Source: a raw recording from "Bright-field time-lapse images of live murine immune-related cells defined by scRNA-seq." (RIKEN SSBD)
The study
Single live mouse cells were filmed in bright field, then isolated with an automated cell picker and profiled by single-cell RNA sequencing, which gave each cell its type. One set covers three cell lines (T cell, leukemia, hematopoietic progenitor); the other covers primary blood CD4+ T, CD8+ T and B cells.

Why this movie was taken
It is one of many single-cell recordings pairing live images with a sequencing-defined type, and was not selected for any event. This cell was assigned to the leukemia line; the lines were imaged as a mixture (inferred from the file name). Greyscale transmitted light, Nikon Ti2-E inverted microscope, 20x objective, one focal plane, no fluorescent marker; brightness is optical contrast and depends on focus. 30 frames, 1 min apart, 0 to 29 min. Single panel, 32 x 32 µm, enlarged 4x from 100 x 100 px (0.08 µm per pixel as shown), with one fixed contrast and no frames dropped or averaged. The crop appears to be re-centred on the cell in each frame (inferred), so travel across the dish cannot be read. No treatment or stimulus is recorded; medium, temperature and substrate are unknown.

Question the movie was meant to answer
What do the shape, outline and internal texture of a cell of this type look like in bright field, and do they change over 29 min?

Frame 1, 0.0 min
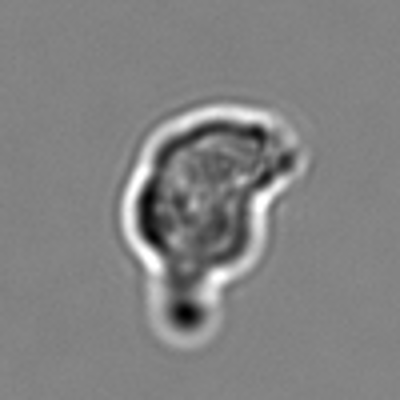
This is a single mouse leukemia-line cell, a blood-derived cell that needs no firm attachment to live. In such cells a thin actomyosin cortex under the membrane sets the outline: even tension rounds the cell, while local actin assembly pushes out protrusions and myosin contraction squeezes the body or drives blebs. A large nucleus typically fills much of the interior, with mitochondria, vesicles and granules packed around it. With no stimulus recorded, the movie probes how this cell shapes itself over half an hour, before sequencing gives its identity.

The cell is already asymmetric rather than rounded up. Its body, about 10 by 13 µm, narrows at one end into a neck carrying a rounded knob, and sends a short, blunt protrusion from the far side, with a concave flank below it. The protrusion's weaker edge contrast suggests that it is thinner than the body. This layout would fit a polarised, amoeboid cell with a front and a uropod-like tail, but one frame cannot show direction. The knob could instead be a bleb or an attached particle or cell fragment.

The interior is mottled, consistent with organelles over and around a nucleus, although no nuclear boundary can be traced with confidence. The continuous, sharply refracting outline suggests an intact cell, but does not prove viability.

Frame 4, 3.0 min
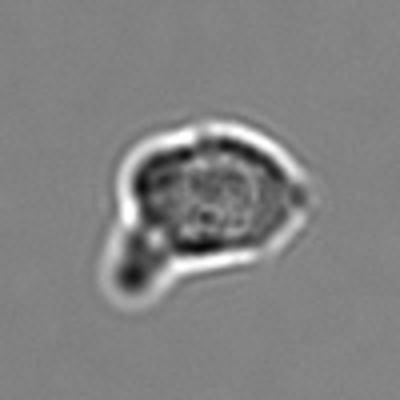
The cell keeps rebuilding the pole opposite the knob, so it is actively generating force and not holding a fixed asymmetric shape. The blunt protrusion becomes a narrow tip with a faint, thin fringe by 1 min. By 2 min the body has rounded up behind a smooth dome, and by 3 min it has stretched again toward a new tapered end. Micrometre-scale changes within a minute fit repeated actin assembly and myosin contraction. The dome could be a pressure-driven bleb, but a lobe lifted out of focus would look similar.

The new tapered end is smooth and weakly refracting, probably thin cytoplasm from which an actin network excludes organelles. Behind it, a curved line bounds the mottled interior and may be part of the nuclear edge.

The knob and neck persist while the body swings relative to them. This favours a uropod-like rear over a short-lived bleb, though an attached fragment remains possible. Travel direction is still unknown.

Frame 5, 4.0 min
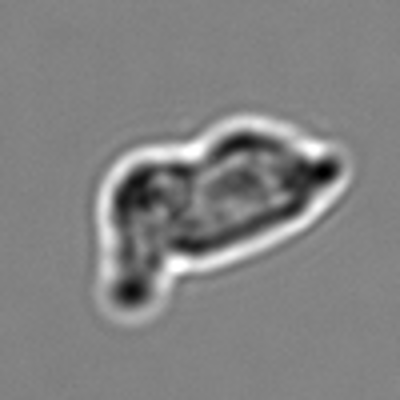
The cell stretches along its long axis and pinches at the waist, probably as myosin contraction squeezes the middle while the pole opposite the knob pushes out. Between the outermost edges of the tip and knob, it lengthens from about 17 to 22 µm in one minute. The body narrows only slightly, while the cell's footprint in the image grows by about a fifth, from roughly 120 to 144 µm². The likely source is height: the cell probably flattens as it extends, redistributing existing volume and not growing.

A notch on one flank now separates two lobes. The lobe nearer the tip holds an oval, pale-rimmed compartment, about 7 by 4.5 µm, that could be part of the nucleus, and the lobe nearer the knob holds coarser texture, probably organelles. The one-sided notch could also be bending around a stiff nucleus; nothing here indicates division.

The thin tapered end has become a compact, strongly contrasting tip, probably thicker or at a different height. The neck widens, and mottled texture now runs toward the knob, favouring cytoplasmic continuity over an attached fragment. With both ends knob-like, the uropod assignment is less secure.

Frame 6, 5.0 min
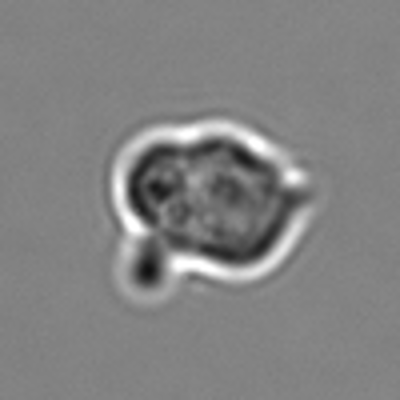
The cell recoils from its stretched state, drawing both ends in and rounding its body within a minute. Knob-to-tip length falls from about 22 to 16 µm while the body broadens. Its footprint also shrinks, from about 144 to 124 µm², so the volume is probably going into height: the cell thickens as it recoils. Cortical tension probably pulls the cell back as protrusion at the tip stops; release of a weak attachment could do the same, but contact with the substrate cannot be seen. The tip shrinks to a small, faint wedge, and the waist notch relaxes to a shallow dent, so the pinch was reversible, further evidence against division.

At the other pole, the mottled cytoplasm withdraws from the broad neck into the body, leaving the knob on a short, narrow stalk. The knob's survival through both extension and recoil supports a lasting tail-like structure, though not a travel direction. Organelles remain concentrated in the lobe beside it, including a compact dark cluster. The probable nuclear outline is now harder to trace, perhaps because rounding shifted it relative to focus.

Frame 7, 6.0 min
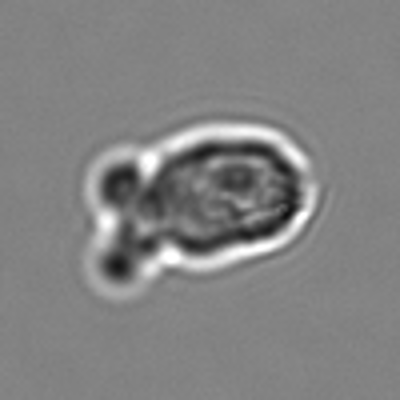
The cell squeezes contents away from the knob-bearing pole, as if that end were contracting while the opposite end fills out. The organelle-rich lobe beside the knob collapses within a minute into a second knob about 3 µm wide, as large and nearly as dark as the first, set off from the body by a sharp cleft. Meanwhile the main body narrows modestly, from about 10.5 to 9 µm, and the faint wedge at the other pole gives way to a broad, rounded end. Myosin constriction at the knob pole, driving cytoplasm forward, would explain all three changes and fits a uropod, though re-centring still hides actual travel. The second knob could instead be a fresh bleb that appeared as the lobe withdrew. Either way, this pole can make a knob indistinguishable from its tail within a minute, so a knob's appearance alone cannot prove that it is the same structure.

The original knob, identified by its position, is joined to the body and its new neighbour by grey, probably cytoplasmic, bridges. The dark cluster can no longer be identified; it may have moved, dispersed or changed focus. A pale-rimmed oval with a dark centre now lies toward the rounded end, possibly part of the nucleus or a large vesicle.

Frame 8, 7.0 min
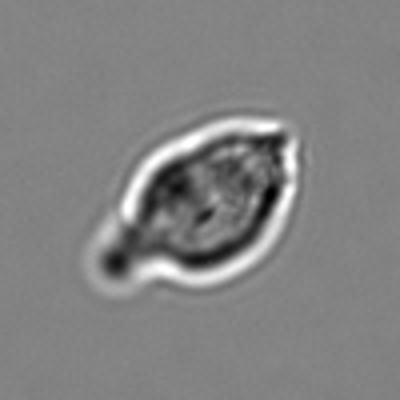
The cell takes its second knob back within a minute, so the cleft that set it off was a reversible constriction and not the start of shedding a fragment. The flank where it sat is now smooth and full, and a dark, coarse patch lies just inside, probably returned cytoplasm and organelles. A local contraction that relaxed would explain this, as would a bleb whose regrown cortex pulled it in. The other knob remains on its tapered neck within a few degrees of the original's bearing, so only that tail-like structure is lasting. Because the squeeze was so brief, it is weak evidence for sustained forward driving of the contents.

At the opposite pole, the rounded end becomes angular, with a small pointed corner and a flattened edge beside it. New actin-based protrusion could be starting there. The pale-rimmed oval has lost its clear form and a small dark rod appears centrally, so internal rearrangement or a focus change leaves the nucleus unidentified.

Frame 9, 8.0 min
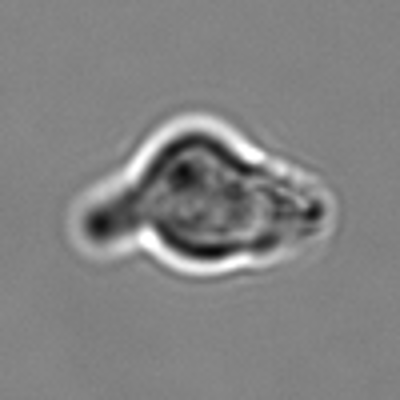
The cell converts the angular pole opposite the knob into a thin protrusion, which supports the earlier suggestion that actin-driven outgrowth was starting there. A weakly refracting, tapered sheet now reaches about 4-5 µm beyond the mottled body, crossed by fine dark streaks that converge on a compact dark tip. The streaks could be membrane folds or actin-rich ribs; the tip could be a thickened or raised edge, or a weak contact with the substrate. A pale curved band separates the sheet from the granular interior, so organelles and probably the nucleus stay behind.

Total knob-to-tip length changes little. The main body instead shortens and bulges on one flank, consistent with contents being gathered centrally between two slender ends. The knob persists on a broader, cone-shaped neck, and the whole axis swings, so the cell keeps its polarity while reorienting or bending.

The dark patch near the bulging flank survives and looks more compact, probably clustered organelles, whereas the small rod is lost or out of focus.

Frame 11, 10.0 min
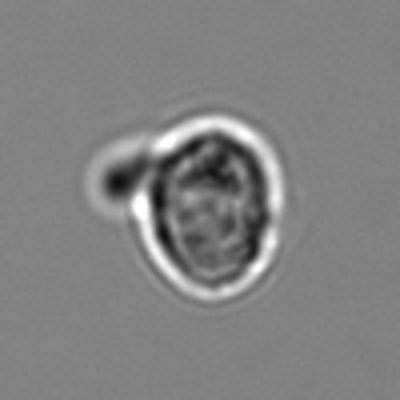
The cell abandons its thin protrusion and rounds up, keeping only the knob-bearing pole. By 9 min the sheet has collapsed into a crumpled fringe 2-3 µm long, with forked streaks converging on a nearly circular body. By 10 min the fringe is gone, leaving shallow irregularities on that flank. Probably actin assembly there stopped and cortical tension pulled the sheet in. The streaks bunching during withdrawal fit membrane folds or collapsing ribs, although weak-contact release is also possible.

The body then lengthens into an oval about 10 by 13 µm, its long axis now lying across the former knob-to-tip line. The cortex may have relaxed at new sites, but the body could also have turned. The knob survives on a short, narrow neck at one shoulder, about 25° round from its bearing at 8 min: the tail-like structure lasts, the opposite front does not.

A branched dark patch lies toward the end nearest the knob, probably clustered organelles. It may be the earlier patch, carried along and spread out.

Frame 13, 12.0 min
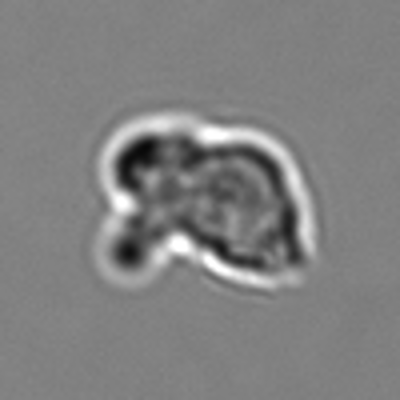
The cell pushes cytoplasm back into its knob-bearing pole and starts a new protrusion on the far flank, ending its rounded phase. At 11 min the tail is a stout process, and its bearing has by now turned about 110° in one direction since the start, in steps of no more than about 30° a minute. By 12 min a lobe about 7 µm across fills that site, and a knob sits on the lobe's other side, roughly 8 µm away. The main body probably contracted while the cortex around the neck yielded. The knob may have been carried sideways, but the old process could instead have swollen into the lobe while a new knob budded beside it, as one did at 6 min. The jump runs against the earlier turning, and the front hardly moves, so whole-cell rotation is unlikely. The rear region thus repeatedly fills and empties, with less certain continuity of its knob.

At 11 min the flank that last carried the fringe opens into a small, weakly refracting protrusion. By 12 min that side ends in a pointed corner, probably renewed actin assembly. Each front is short-lived, but protrusion recurs on the side away from the knob.

A curved pale margin encloses a rounded, mottled compartment in the main body, probably the nucleus, held outside the new lobe. The branched dark patch is no longer identifiable; the lobe's dark arc may simply be its thick edge.

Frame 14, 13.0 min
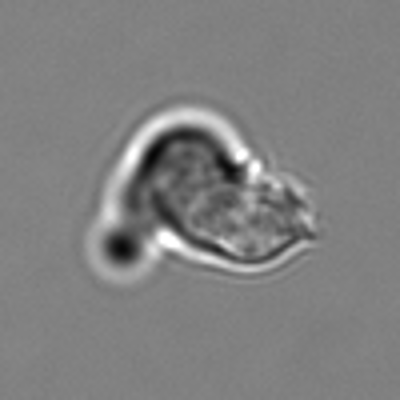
The cell replaces its pointed corner with a broad, ruffled front, probably because actin assembly has spread along that side. Between the notched flank and a new sharp tip, the smooth, strongly refracting edge gives way to a weakly refracting, frilled margin about 7 µm long. Fine streaks run into it, fitting folded membrane or actin-rich ribs. Unlike the sheet at 8 min, granular texture continues almost to this edge, so a flattened part of the body seems to be joining the protrusion.

Behind it, the lobe near the knob broadens into a smooth dome, and the notch on its flank deepens and lies nearer the front. Either the constriction shifted as contents flowed, or a new one formed. The knob stays on a short neck, so the two ends are again clearly different.

A pale curved margin still encloses mottled material, now nearer mid-cell, perhaps the displaced nucleus. The dark rim now follows the dome, supporting the thick-edge reading.

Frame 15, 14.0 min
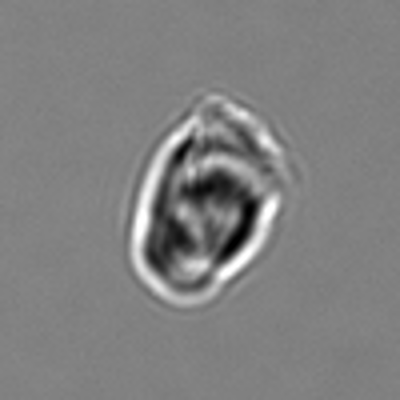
The cell gathers itself into a compact oval, about 9 by 15 µm, and for the first time shows no separate knob. Its footprint drops from about 119 to 103 µm², so the contents are probably piled thicker. The domed lobe, deep notch and narrow neck are gone, probably because cortical tension drew the lobes into one body. The pole roughly where the knob lay is now a small blunt end with a pale patch inside and a slight dent beside it, so the knob may have been reabsorbed there. It could also have detached, or tucked above or below the body.

The front persists in a new form: a weakly refracting cap 4-5 µm deep, bearing fine curved streaks, covers the opposite end. Actin assembly probably shifted along the cortex, although the cell could have turned. A pale arc divides the cap from the dark, patchy interior, as at 8 min, fitting organelles held back from the front. The stronger internal contrast may reflect a thicker body or changed focus; the nucleus cannot be identified.

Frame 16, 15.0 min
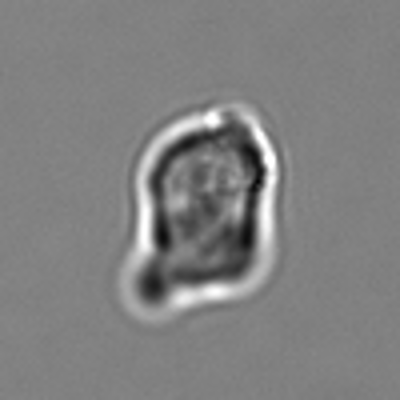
The cell pulls in most of its frilled cap and again carries a knob at the opposite pole, restoring its two unlike ends. The knob, about 3.5 µm wide and of its usual size and contrast, projects from one corner of that pole, close to where it was lost. This makes detachment at 14 min unlikely: it was probably tucked above or below the body, or briefly absorbed and pushed out again, though a new bleb at the same site is possible. Its site seems to last even when its shape does not.

At the front, a smooth, strongly refracting edge replaces nearly all of the cap, leaving a small, dark, weakly refracting corner. Actin assembly probably stopped there while cortical tension gathered the sheet in.

The pale arc is gone, and fine granular texture now nearly fills the body. The coarse dark patches faded so quickly that changed thickness or focus is likelier than organelle loss, and the nucleus remains unidentified.

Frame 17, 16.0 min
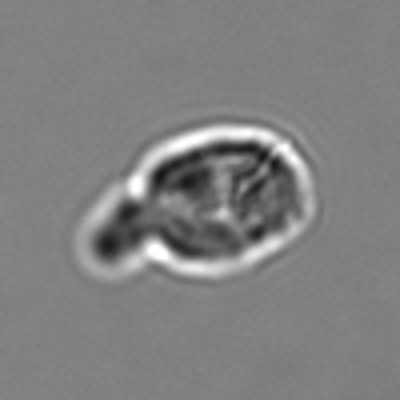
The cell realigns around its tail: the knob becomes a stout, two-part process about 6 µm long, directly in line with an egg-shaped body instead of jutting from a corner. Symmetric constrictions now flank its base, and grey cytoplasm runs through the neck. A contractile cortical ring could be squeezing this pole while cytoplasm enters the process, making it look more like a uropod. Overall length stays near 17-18 µm, so the body has mainly reshaped while the tail's bearing swung by about 33°. This strengthens the case for a lasting tail site, although travel direction remains hidden.

At the opposite pole, the remnant corner is replaced by a broad, rounded cap with a thinner, weaker edge. A sharp crease runs inward from a small nick at its border, beside several fine streaks, probably folded membrane as a new front spreads or overlaps the body.

Pale lines now divide the interior into darker patches. They could be nuclear margins, gaps between organelles or surface folds, so the nucleus remains unidentified.

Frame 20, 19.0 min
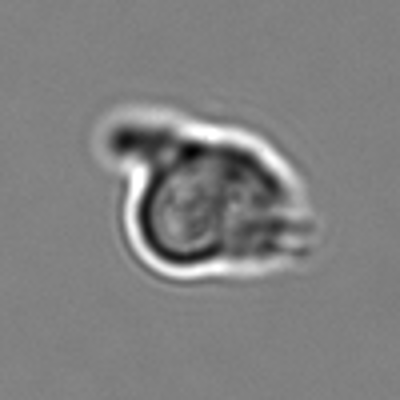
The cell runs through another contract-and-extend cycle, ending with a new front. By 17 min it has drawn into a compact oval about 9 by 11.5 µm, with the smallest footprint so far, the creased cap smoothed away and only a short stub of tail visible. The body's outline runs unbroken across the stub, so the tail was probably tilted partly above or below the body and not drawn in. By 18 min the tail is out again and the opposite pole tapers into a weakly refracting sheet with a beaded, notched edge. By 19 min that sheet has broadened, and two dark streaks about 4 µm long run to its margin, probably actin-rich ribs or membrane folds.

The 16 min cap therefore did not itself spread into a lasting front, and the straight tail alignment was brief: the tail now projects from a shoulder. From 16 to 19 min its bearing turns a further 60°, in the same direction as during the first 11 min, so the cell may be crawling along a curve or pivoting gradually.

A round, finely mottled compartment sits behind a pale arc at 18 min and fills the smooth rear lobe at 19 min. It is the best nuclear candidate so far, although focus could contribute to its rings. Its position fits a nucleus held back while thin cytoplasm advances.

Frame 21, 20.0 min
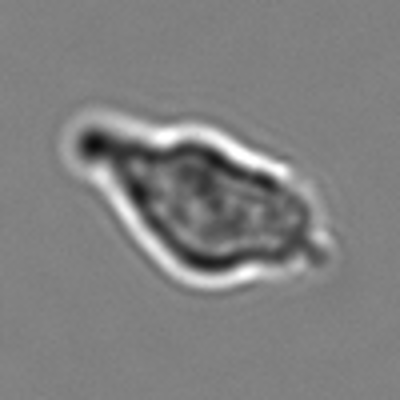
The cell stretches into a spindle, drawing its bulging rear lobe into line between tail and front. Knob-to-tip length rises from about 18.5 to 22 µm while the body narrows only slightly, from roughly 10.5 to 10 µm, and the footprint grows by about a tenth. As at 4 min, the cell is probably flattening while its volume is redistributed. Lateral cortical contraction probably squeezes the contents lengthwise. Pulling between weak attachments at the two ends would look similar. The hollow beside the tail opens into a straight, tapering flank, and the tail leaves its shoulder to form a cone ending in the knob.

At the front, the broad sheet is mostly gone. Granular cytoplasm now reaches a blunt, narrow end, from which a spike about 2 µm long projects near where the streaks met the margin. It is probably a surviving rib or gathered fold, though a new filopodium-like protrusion is possible.

The round compartment loses its outline amid coarser mottling, perhaps through deformation or a focus change, so the nuclear assignment remains provisional.

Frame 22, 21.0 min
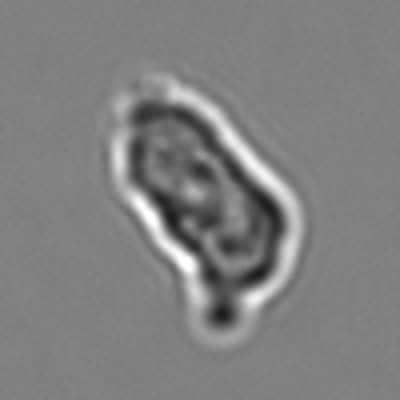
The cell either pivots nearly end for end or switches its polarity within this minute: a compact knob now lies almost 130° from the tail's previous bearing, about 55° from where the front spike pointed. The knob's size and contrast match the old tail, and the body still bulges on the same side when followed from knob to front, which would fit a pivot about a weak or single-point attachment. Yet a pivot would run against the gradual turning seen until now and be about four times faster than its fastest step. A switch, with the spike thickening into a new knob while the old tail withdrew, needs only a 55° turn in the prevailing direction, and this cell has made knobs within a minute before. T cells expressing active ezrin occasionally reverse their polarity and rear cap together (PMC3619129). Neither reading can be excluded, so the tail's continuity is uncertain here.

The body stays elongated and its footprint stays large. Its fullest region is now close to the knob, whose conical neck is short. Only a faint fringe about 2 µm deep caps the opposite end, suggesting little active protrusion there.

Dark patches flank a pale spot mid-cell, and a pale curve bounds the contents beside the knob. The latter could be a nuclear edge held rearward, but folds or focus remain possible.

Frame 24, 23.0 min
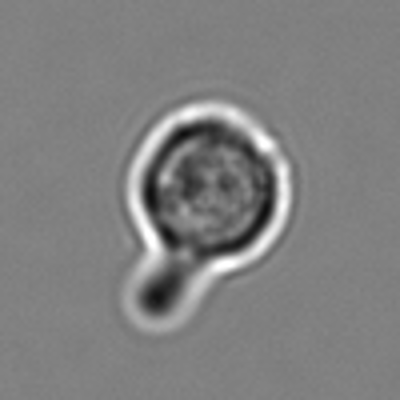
The cell rounds up while keeping its tail, ending another brief attempt at a front. By 22 min the body has shortened and broadened, and the faint fringe has become an angular sheet beside a new knob about 3 µm wide, much paler and finer-edged than the tail. By 23 min both are gone, leaving a nearly circular body about 11 µm across with a small nick on its edge. Cortical tension probably drew the front in once actin assembly stopped there. The brief knob could have been a bleb or gathered membrane; if polarity switched at 21 min, it could also be a remnant of the old tail.

The tail meanwhile lengthens to about 6 µm and thickens behind a narrow neck, probably as rounding squeezes cytoplasm into it. Its bearing swings by about 34°, resuming the gradual turn. The straight pale lines crossing the body at 22 min vanish as it rounds, favouring surface folds. A large, finely mottled compartment with a partial pale rim now nearly fills the body. It could be the nucleus with organelles overlying it, but its rim parallels the outline and may be partly optical.

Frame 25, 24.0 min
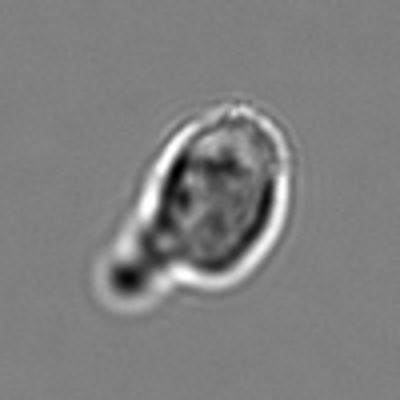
The cell ends its rounded phase and begins another front roughly opposite the tail, so the round state is again a brief pause and not the loss of polarity. The body goes from nearly circular to an egg about 9 by 13 µm, and its far end trades a strong, smooth edge for a weak, finely notched one. That margin probably marks thin cytoplasm where actin assembly has restarted. A pale zone about 4 µm deep lies behind it, bounded by an irregular dark band, probably organelles held back.

At the tail, the stout process becomes a compact knob on a wide, cone-shaped base, its bearing turning about 20° further in the same direction. One flank runs nearly straight into it while the other stays notched, so the narrow neck probably yielded on one side and cytoplasm merged with the body. A pale, dark-rimmed spot in this base could be a vesicle or a fold.

The partial rim seen at 23 min is gone, so it was probably in part an optical effect of the rounded body, and no nucleus can be identified.

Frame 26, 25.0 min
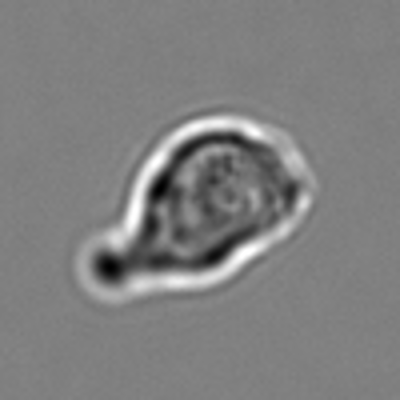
The cell redirects its front within a minute, so the margin that was thinning at 24 min again fails to become a lasting protrusion. A smooth, strongly refracting edge replaces that notched cap and its pale zone, while a weak margin about 6 µm long, ending in a small pointed corner, appears further round the body. Actin assembly probably stopped at one site and began or persisted at the other. The knob-to-front axis swings about 30°, but the knob's own bearing moves only about 10°, so whole-cell turning explains little of it.

A rigid turn cannot explain the tail base, where the notched flank fills and straightens while the formerly straight flank becomes pinched. Cytoplasm probably shifted across the neck as cortical tension changed sides. The knob persists and overall length stays near 18-19 µm.

A rounded, finely mottled compartment about 8 µm across, partly pale-rimmed, fills the broad body. It is again a plausible nucleus, held out of the tail base, but rings paralleling the cell outline could be optical. The base's pale spot is gone, favouring a transient fold or focus change.

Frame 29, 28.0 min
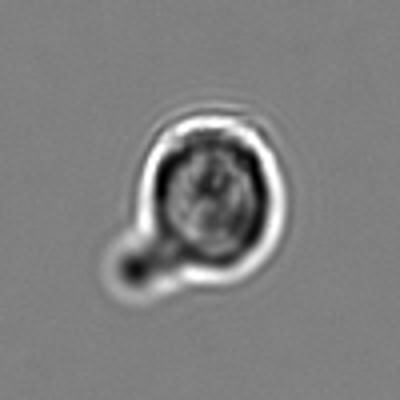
The cell completes another spread-stretch-recoil cycle, with its tail in place and almost unmoving in bearing throughout. The weak margin seen at 25 min opens by 26 min into a frilled front about 9-10 µm wide, extending some 4 µm past the granular body, so actin assembly had probably persisted there. By 27 min that sheet is gone: granular cytoplasm fills a broad forward lobe behind a shallow waist, leaving only a pointed corner with a faint fringe. Contents probably flowed forward as the cortex squeezed the middle, lengthening the cell to about 19.5 µm. By 28 min the lobe has been drawn back into an oval body about 10 by 12 µm, and the footprint falls by about a fifth, probably as cortical tension gathers the cell into a thicker shape. The reversible waist again argues against division.

The tail neck shortens at 26 min, elongates during stretching, then shortens again, while its knob persists.

A rounded, mottled compartment stays in the rear body throughout, about 8 µm across at 28 min. The pale arc across the waist at 27 min gives the best support for a nucleus there; at 28 min the compartment nearly spans the body, and its rim could be the inner edge of the refracting outline.

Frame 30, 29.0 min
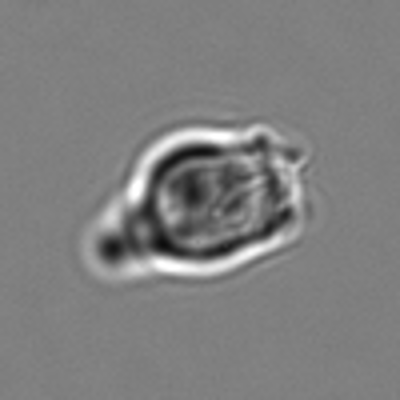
The cell ends the recording by polarising again: its brief oval form gives way to a new front roughly opposite the tail. The body's long axis moves into line with the knob, and knob-to-front length rises from about 17 to 18.5 µm. The smooth far edge becomes a weak, jagged margin about 7 µm long, with a small bump and a spike about 2 µm long. Actin assembly has probably restarted there, the spike being a rib, a filopodium-like protrusion or a gathered fold.

The knob persists on a broad neck holding a pale, dark-rimmed spot, perhaps a vesicle or fold. A pale-rimmed, mottled compartment, now about 8 by 6.5 µm, elongates with the body, as a deformable nucleus might, but streaks obscure its front edge and the rim still parallels the outline.

Over 29 min, then, this cell's outline and texture changed from minute to minute: fronts were short-lived, while a tail-like pole kept recurring. That pole mostly turned gradually in one direction, broken by abrupt shifts at 12 and 21 min. Travel, and whether that pole is a true uropod, remain unresolved.

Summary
This leukemia-line cell probably shapes itself through competition between actin assembly, which pushes out thin fronts, and contractile cortical tension, which pulls them in and moves its contents; neither actin nor myosin was labelled. It never settled into one form. It stretched to about 22 µm at 4 and 20 min, and to about 20 µm at 1, 8, 21 and 27 min, and drew into compact or rounded forms around 2, 5, 10, 14, 17, 23 and 28 min. Its footprint tended to grow as it lengthened, from about 92 to 144 µm², while the body narrowed only slightly, so the cell probably flattens when it stretches and thickens when it recoils. Thin, ribbed or frilled fronts appeared at 8, 13-14, 18-19, 22, 26 and 29 min, most of them withdrawn within one to three minutes.

On the side away from most fronts, a knob about 3 µm wide recurred with nearly constant size and contrast. It was not separately visible at 14 min, and at 17 min it was probably tilted partly out of view. Its bearing turned gradually in one direction, by about 110° in the first 11 min and 60° more from 16 to 19 and again from 22 to 25 min, as in curved crawling or slow pivoting. It jumped abruptly at 12 min, perhaps because a new knob formed, and at 21 min, by pivoting or by a polarity switch. Constrictions relaxed within a minute or so, and no division, fragmentation or collapse was seen. Because the crop follows the cell, travel remains unknown.

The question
The movie answers the question for this cell, but only partly for its type. The cell is usually elongated and asymmetric, with a body roughly 9-11 µm wide, a strongly refracting edge over thick regions, a weak, frilled edge at fronts, and a mottled interior. All three features change within minutes: compare the knob-bearing shape at 0 min, the pointed oval at 7, the capped oval without a separate knob at 14, the elongated body at 21 and the new jagged front at 29. Texture is the least secure, since thickness and focus also alter it. In sampled frames from three other recordings of this line, two cells carry a similar knob and changing fronts, one of them trailing a thin fibre from the knob, while the third stays round. Two progenitor-line cells are rounded with small bumps and no tail. The shape is therefore shared within the line but not universal. In human chronic lymphocytic leukemia cultures, likewise, only 10-38% of cells polarise spontaneously (PMC7010256). A single frame would describe even this cell poorly.

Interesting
1. Fronts reappeared about every 3-5 minutes. This could reflect excitable actin assembly limited by cortical tension. Recurrence is clear, but a true rhythm is uncertain from six episodes in one cell. Faster imaging of labelled actin and myosin in many cells, with Arp2/3 or ROCK inhibitors, would test it.

2. The tail site outlasted the fronts, and its base repeatedly filled and emptied (4-7, 12, 25 min). It could be a uropod with a contractile neck; in T cells a contracted uropod needs myosin II (PMC3619129). Similar knobs in two sister cells, one with a trailing fibre, support this, although no fibre is detectable here. My confidence is moderate, weakened by the jumps at 12 and 21 min. Phospho-ERM, CD44 and myosin labelling, with z-stacks and uncropped tracking, would show whether it is a molecular and migratory rear, and whether the one-way turning is real steering.

3. A mottled, pale-rimmed compartment about 8 µm across often lay behind the front, as at 18-19 and 25-29 min. It could be a deformable nucleus kept out of the thin sheet and out of the tail; leukocytes usually carry the nucleus forward in the body (PMC12307229). My confidence is low to moderate, because the rim parallels the outline and could be optical. A live DNA dye imaged in three dimensions would settle it.

